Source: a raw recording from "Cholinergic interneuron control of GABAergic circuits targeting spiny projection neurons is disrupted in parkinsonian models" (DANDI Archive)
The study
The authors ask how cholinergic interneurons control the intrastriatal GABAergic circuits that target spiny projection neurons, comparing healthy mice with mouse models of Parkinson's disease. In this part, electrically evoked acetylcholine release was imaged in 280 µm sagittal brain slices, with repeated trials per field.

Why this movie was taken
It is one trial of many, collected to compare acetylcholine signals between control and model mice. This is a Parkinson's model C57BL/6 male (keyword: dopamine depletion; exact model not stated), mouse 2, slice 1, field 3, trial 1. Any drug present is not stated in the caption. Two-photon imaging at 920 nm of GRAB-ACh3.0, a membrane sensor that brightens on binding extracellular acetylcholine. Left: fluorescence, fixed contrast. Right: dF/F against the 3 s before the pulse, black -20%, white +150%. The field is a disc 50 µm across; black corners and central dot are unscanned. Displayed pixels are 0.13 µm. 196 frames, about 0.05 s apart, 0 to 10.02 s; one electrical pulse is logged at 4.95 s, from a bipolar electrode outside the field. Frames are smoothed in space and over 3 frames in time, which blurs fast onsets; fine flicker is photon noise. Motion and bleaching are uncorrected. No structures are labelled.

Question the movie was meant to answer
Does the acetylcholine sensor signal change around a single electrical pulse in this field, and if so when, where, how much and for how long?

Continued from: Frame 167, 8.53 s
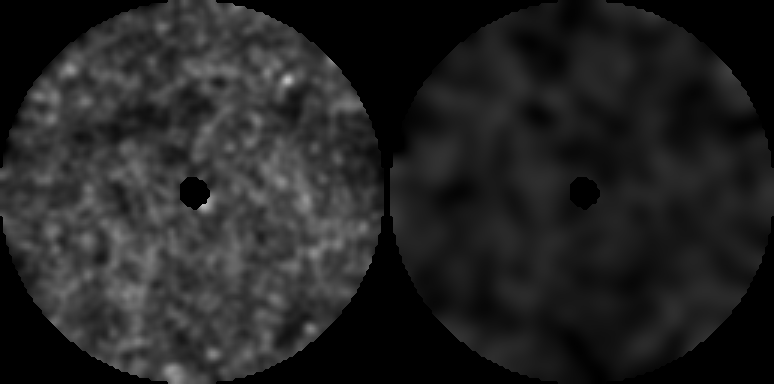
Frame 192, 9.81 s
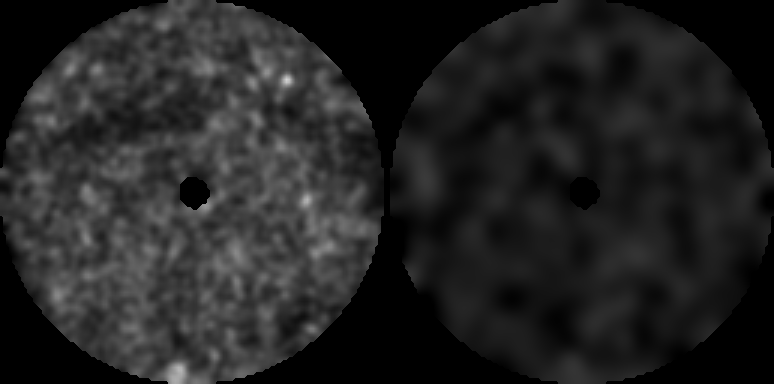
Acetylcholine signalling stays at about its resting level from 3.6 to almost 4.9 s after the pulse, with no delayed release. Mean dF/F lies about 3% below baseline, as the slow fade seen since the start would predict, so a lasting fall in tone is not evident. A dip bordering the unscanned centre at 9.15 s gives way to a slight rise nearby at 9.40 s, so neither marks a local change in acetylcholine. The sensor-poor band and brightest puncta hold their places, so a focus shift is unlikely to be hiding a slow change.

Cholinergic axons in this Parkinson's-model tissue can therefore still release acetylcholine together, and clearance can still end the signal within about a second. Direct axonal excitation remains the likeliest trigger, but the electrode could also have recruited glutamatergic inputs that excite the interneurons, and this movie cannot separate the two. Whether dopamine loss changed the size or decay of the transient needs control mice and repeated trials.

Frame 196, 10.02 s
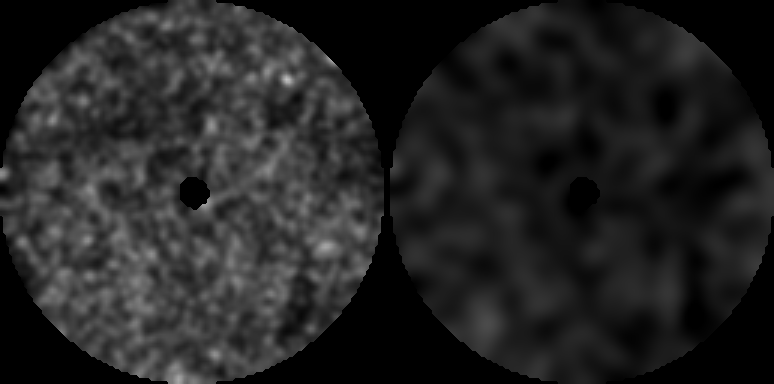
Acetylcholine signalling ends the trial at about its resting level, 5.1 s after the pulse, with no late release and no undershoot beyond the slow fade, which leaves mean dF/F about 3% below baseline. A dip in the lower neuropil at 9.87 and 9.92 s is gone by 9.97 s. A small rise toward the lower left rim, present from 9.92 s, is strongest at 10.02 s, where the noise is also greatest, so neither marks a change in acetylcholine. The coarser mottling in this last frame resembles that of the first, probably because fewer frames are averaged at the ends of the recording, which supports my early reading of noise.

Over the whole trial, cholinergic axons gave one synchronous response that raised dF/F by about 88% averaged over the field, and by 100-125% near the centre, within about 0.1 s and had cleared by about 1 s. The tissue's return to rest does not show that its terminals have fully recovered, which a second pulse would have to test.

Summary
Cholinergic axons branch densely through striatal neuropil and release acetylcholine, which diffusion and acetylcholinesterase clear; GRAB-ACh3.0 in cell membranes reports what is bound. From 0 to 4.83 s the tissue rested, with no transient above noise, though asynchronous tonic release could be hidden. Over the trial, dF/F also faded slowly, from about +8% to -3%; five comparison recordings, two of them from a control mouse, fade similarly, so bleaching is likely. Around the 4.95 s pulse, axons released acetylcholine almost together, probably by direct excitation. The rise at 4.88 s most likely reflects frame averaging. dF/F reached about 100-125% near the centre at 4.98 s and peaked at 88% averaged over the field at 5.04 s, when the outer neuropil averaged 85-90%. The outer lag fits scan timing better than spreading transmitter. A sensor-poor band and nearby patches responded weakly. Sensor occupancy then fell everywhere, with a time constant of 0.2 s, probably limited partly by sensor unbinding. It was about 5% by 5.55 s and near zero by 5.8-6 s. No second release or clear undershoot followed through 10.02 s, which does not show that interneurons were silent or terminals fully recovered.

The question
Yes, the acetylcholine signal changes: there is one transient, locked to the pulse within the timing blur. Flat frames to 4.83 s, the rise at 4.88-4.98 s, the peak at 4.98-5.04 s, the decline from 5.09 s and the return by about 5.8-6 s show it. It covers nearly the whole field, weakest in the sensor-poor structures, and raises most neuropil by roughly 70-125%. Half the peak is lost by about 5.19 s. The movie answers when, where and how long clearly at this resolution, but how much only partly: averaging lowers the peak, and dF/F is not concentration. Cause and exact onset remain unresolved. So does any disease effect: two trials of one control field peaked lower (32% and 54%), and this and four other model trials reached 87-133%, but that is too few fields, and the two control trials themselves differ widely.

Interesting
1. The sensor-poor band rose only about 50-60% at 4.98 s, and the patch by its end 20-25%. That patch holds the brightest resting punctum, which gained only about 12% around the peak, so its light is probably autofluorescence or sensor out of reach of acetylcholine. The band may be a fibre bundle or cell body with little release, or background light may dilute its ratio. The weak response is fairly certain, its cause is not. Structural labelling, spectral separation and applied acetylcholine would test this.

2. No clear shared undershoot follows the burst beyond the slow fade, although interneurons often pause after synchronous excitation. The pause may be weak here, or resting occupancy too low to reveal it. Confidence is low. Recording interneuron firing while imaging, with a muscarinic antagonist to measure tonic signal, in control and depleted mice, would separate these.

3. Decay fits a single exponential, without prolonged release despite presumed loss of dopamine restraint, and the control trials decay at the same 0.2 s. One pulse may fire axons only once, autoreceptors may limit more, or sensor unbinding may set the pace in both. The smooth shape is well supported, the mechanism a guess. Paired pulses, M2/M4 or D2 drugs, cholinesterase inhibition and more control mice would help.

